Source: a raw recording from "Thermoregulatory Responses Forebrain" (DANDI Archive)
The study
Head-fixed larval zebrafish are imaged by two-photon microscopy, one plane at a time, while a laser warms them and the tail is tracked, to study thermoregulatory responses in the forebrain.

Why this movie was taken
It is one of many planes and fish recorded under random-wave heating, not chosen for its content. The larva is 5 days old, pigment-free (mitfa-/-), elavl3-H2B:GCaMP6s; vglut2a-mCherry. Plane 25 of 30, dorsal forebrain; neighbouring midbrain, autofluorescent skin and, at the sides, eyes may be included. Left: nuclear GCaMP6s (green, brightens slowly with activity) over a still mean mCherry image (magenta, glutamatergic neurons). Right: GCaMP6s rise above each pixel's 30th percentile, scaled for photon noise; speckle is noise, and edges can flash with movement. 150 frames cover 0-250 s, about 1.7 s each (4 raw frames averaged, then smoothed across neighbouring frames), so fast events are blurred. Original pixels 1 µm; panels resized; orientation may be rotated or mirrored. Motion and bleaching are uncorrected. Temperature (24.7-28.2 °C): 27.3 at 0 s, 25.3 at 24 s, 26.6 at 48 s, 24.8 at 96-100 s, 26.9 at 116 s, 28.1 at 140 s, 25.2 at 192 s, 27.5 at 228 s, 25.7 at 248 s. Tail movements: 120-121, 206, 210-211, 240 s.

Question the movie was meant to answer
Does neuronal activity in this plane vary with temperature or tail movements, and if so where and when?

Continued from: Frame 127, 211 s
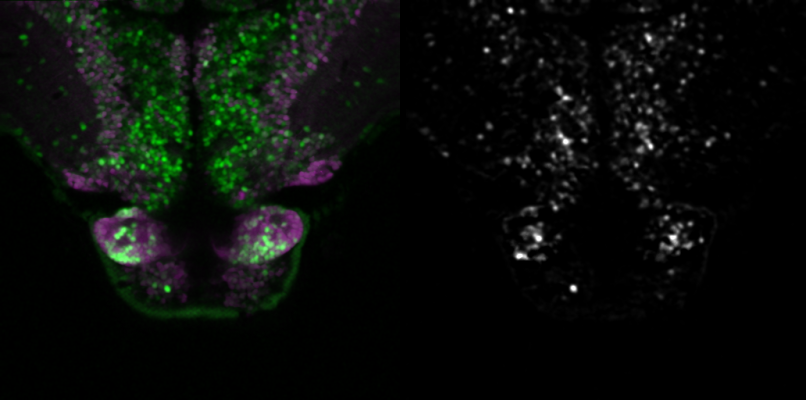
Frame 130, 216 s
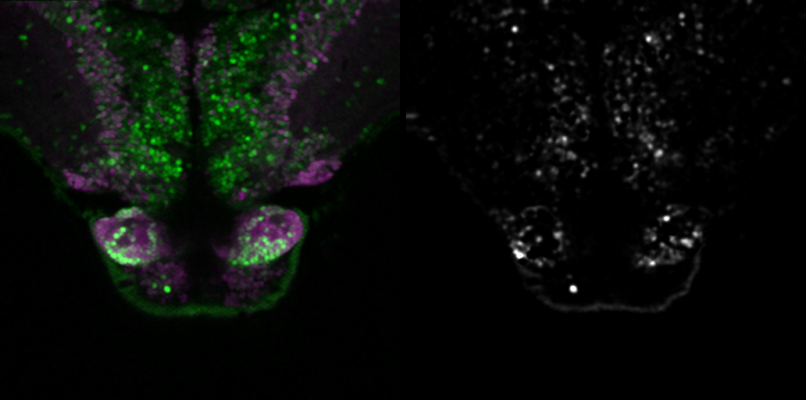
Midbrain activity around the swims winds down as the fish cools from 26.7 °C (212 s) to 26.0 °C (216 s). Summed medial fluorescence stays about 20% up until 213 s and has halved by 216 s; many nuclei dim in place, as expected when firing stops and nuclear calcium clears. A similar decay followed the 121 s swim, also within seconds of a warm turn. The timing therefore fits a swim response, but with both swims so close to warm turns, cooling onset could contribute. The fast cooling after 144 s, without a swim, brought no such surge, which favours the swim. The decline is not uniform: one nucleus on each side brightens from 213 s, and only one of them is still strong at 216 s.

Displacement also contributes. From 213 s the skin outline is drawn inward, rims appear around dark midbrain nuclei, and the thin edge bands strengthen in both habenulae as their central cells fade. Discrete habenular nuclei that rise at 213 s and persist, one medial and, in the other habenula, one toward the midbrain, may be firing. The latter has tended to look bright when the outline is drawn in, so refocusing may add to it.

The telencephalic nucleus stays bright as skin returns, so its rise at 211 s was probably not refocusing alone.

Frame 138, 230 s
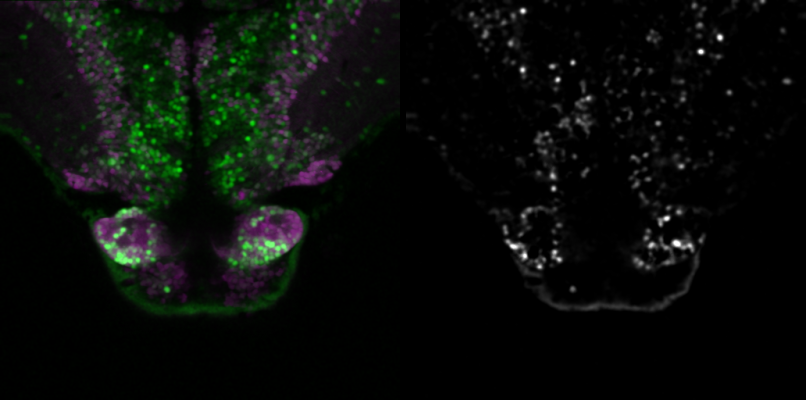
The medial midbrain falls quiet, and warming-active neurons then fire as the fish warms quickly to its 27.5 °C peak (228 s). Many medial nuclei dim in place by 218 s and are weak through 221-225 s. They reach their lowest level during the warming from 26.0 °C (220 s), so that firing belonged to the swims rather than to warmth.

At 227-230 s discrete midbrain nuclei brighten on both sides, some far from the habenulae. Several, including the lateral midbrain nucleus and two far from the habenulae, are the ones that peaked at earlier warm turns, with the outline wide at some turns and drawn in at others. Warming is therefore the likely drive of those cells, again without swimming. The rest of the abrupt change is less secure, because the skin outline moves sharply inward and the habenular edge bands return together.

One habenula's central nucleus stays bright until 225 s, then vanishes, and the telencephalic nucleus drops by 230 s, both probably partly through refocusing. In the other habenula, a central nucleus rises with the warm turn, as before. The nucleus toward the midbrain stays bright, which suggests sustained firing, although it also tends to brighten when the outline is drawn in. Between 218 and 221 s a cooling-active nucleus in each region had its own brief peak.

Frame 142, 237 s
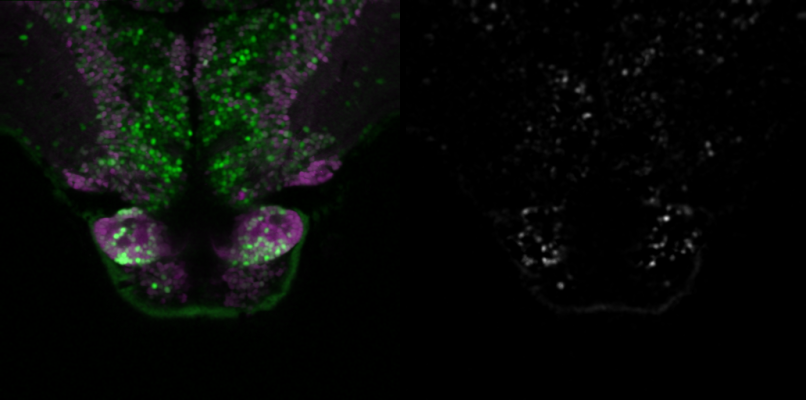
Warming-active neurons go quiet as the fish cools from 27.5 °C (228 s) to 26.3 °C (236 s), still without swimming. Midbrain nuclei on both sides, including those far from the habenulae, hold to about 232 s and then fade by 235-237 s. The nuclei among them that have peaked at each warm turn also faded after the earlier ones, so loss of the warming drive followed by calcium clearance is the likely cause in those cells. The skin outline returns from its most inward position over the same seconds, the habenular edge bands fade, and one telencephalic nucleus disappears as its neighbour emerges. A passing depth shift therefore explains much of the wider exchange.

The total habenular signal was highest at 232 s, when the outline was most drawn in, and has fallen sharply by 237 s, so this swing says little about habenular firing as a whole. In one habenula, the nucleus toward the midbrain stays bright while nearly everything around it dims, which supports sustained firing apart from this temperature turn. Its neighbour, which rose at 228 s, is largely gone by 233 s; refocusing probably added to its changes.

Scattered habenular cells remain active on both sides. The quiet midbrain gives a low baseline for the swim at 240 s.

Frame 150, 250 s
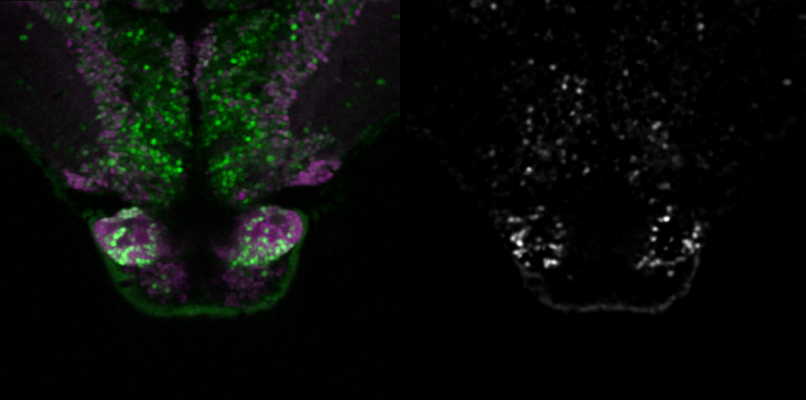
A swim at 240 s evokes almost no midbrain firing, and cooling-active neurons rise as the fish falls to 25.7 °C (248 s). Summed medial midbrain fluorescence stays at its usual level through 240-245 s, with mainly faint streaks far from the habenulae, against rises of about 30% after the 121 s swim and 20% around the 206-211 s swims. The swim response therefore depends on something more, such as bout vigour, arousal or thermal context: both earlier surges fell within seconds of a warm turn, while this bout comes in slow cooling.

By 248-250 s the lateral habenular nucleus and the midline midbrain nucleus that fired at earlier cold turns are bright again, which supports cooling as their drive. Warming-active nuclei stay dark.

Much of the broader habenular brightening is displacement: from 243 s the skin outline moves inward, the edge bands return together and the telencephalic nuclei fade. Lateral cells in one habenula and a medial row in the other strengthen through 248 s while the outline has stopped moving, so some firing is likely there, from cooling or as a delayed effect of the swim. Scattered midbrain nuclei rise modestly by 250 s. Overall, particular cells follow warming or cooling, while the habenular total does not establish tuning.

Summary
This plane holds probable habenulae, a cap of dorsal telencephalon and a large midbrain field, probably mostly tectum. Three things overlap in it. First, a minority of neurons follow changing temperature. Warming-active nuclei, mainly in the midbrain with a few in the habenulae, peak within a few seconds of each warm turn (near 32, 48, 80, 116, 140, 180, 208 and 228 s). Cooling-active nuclei, including a lateral habenular one and a midbrain one near the midline, do the opposite, peaking near the cold turns (for example 24, 96-100, 124, 168, 192 and 216-220 s). Second, medial midbrain neurons fire together around swims: their summed fluorescence rises about 30% at 122-124 s and 20% at 211-213 s, decaying over several seconds each time, but hardly changes after the 240 s swim. Third, the brain moves in depth throughout. The skin outline widens and narrows on all sides, most strongly at 107, 163, 174 and 232 s, exchanging visible cells and producing the habenular edge bands.

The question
Yes, for some cells. Outside the swims, and after allowing for depth, about a quarter of detectable midbrain and habenular nuclei correlated clearly with the recent rate of temperature change, against about 3% or fewer when the temperature trace was shifted in time; cells' preferences held in both halves of the recording. Warming and cooling types were mixed. Rate explained them better than absolute temperature: one midbrain nucleus responded at 34 s, after a 26.0 °C turn, yet was quiet at 60 s and 26.3 °C. The regional averages hide this. Total habenular signal mainly followed the outline, brightest when it was drawn in, and showed no clear temperature tuning of its own. Swim-related medial midbrain firing is well supported for 121 s and 206-211 s, because depth shifts elsewhere changed the summed fluorescence by only a few per cent. Both episodes began close to a warm turn, so swimming and thermal context are not fully separated, although fast cooling after 144 s gave no such surge.

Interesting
1. Neighbouring neurons carry opposite signals, some for warming and others for cooling. Such opponent cells could tell the fish whether its surroundings are improving or worsening. Confidence is moderate to high that these cells exist and moderate that they follow rate, since this is one fish and depth also varied. Cooling-type nuclei also exceeded chance in three other fish, warming-type in only one. Steps with long holds, imaged volumetrically with a calcium-insensitive nuclear label, would separate rate from level.

2. The medial midbrain responded to swims near warm turns (121, 206-211 s) but not to one in slow cooling (240 s). Thermal context, arousal or bout vigour might gate motor-copy or sensory signals. Confidence is moderate for the difference and low for its cause, with so few bouts. Many swims at matched temperatures and vigour, with fictive swimming in paralysed fish, would test this.

3. The depth of the brain itself followed heating: the outline tended to widen as temperature rose and narrow as it fell (correlation 0.49 with the rate of change). Thermal expansion of tissue or mounting could do this, and it can imitate a habenular response to cooling. Central habenular cells at 206-210 s brightened while the outline was wide, against this rule, so firing is more likely there; other larvae also show ongoing habenular firing at rest (PMC9450562). Confidence is high for the confound in this fish and low to moderate for its cause. Imaging fixed or activity-silenced fish under the same waves would test it.

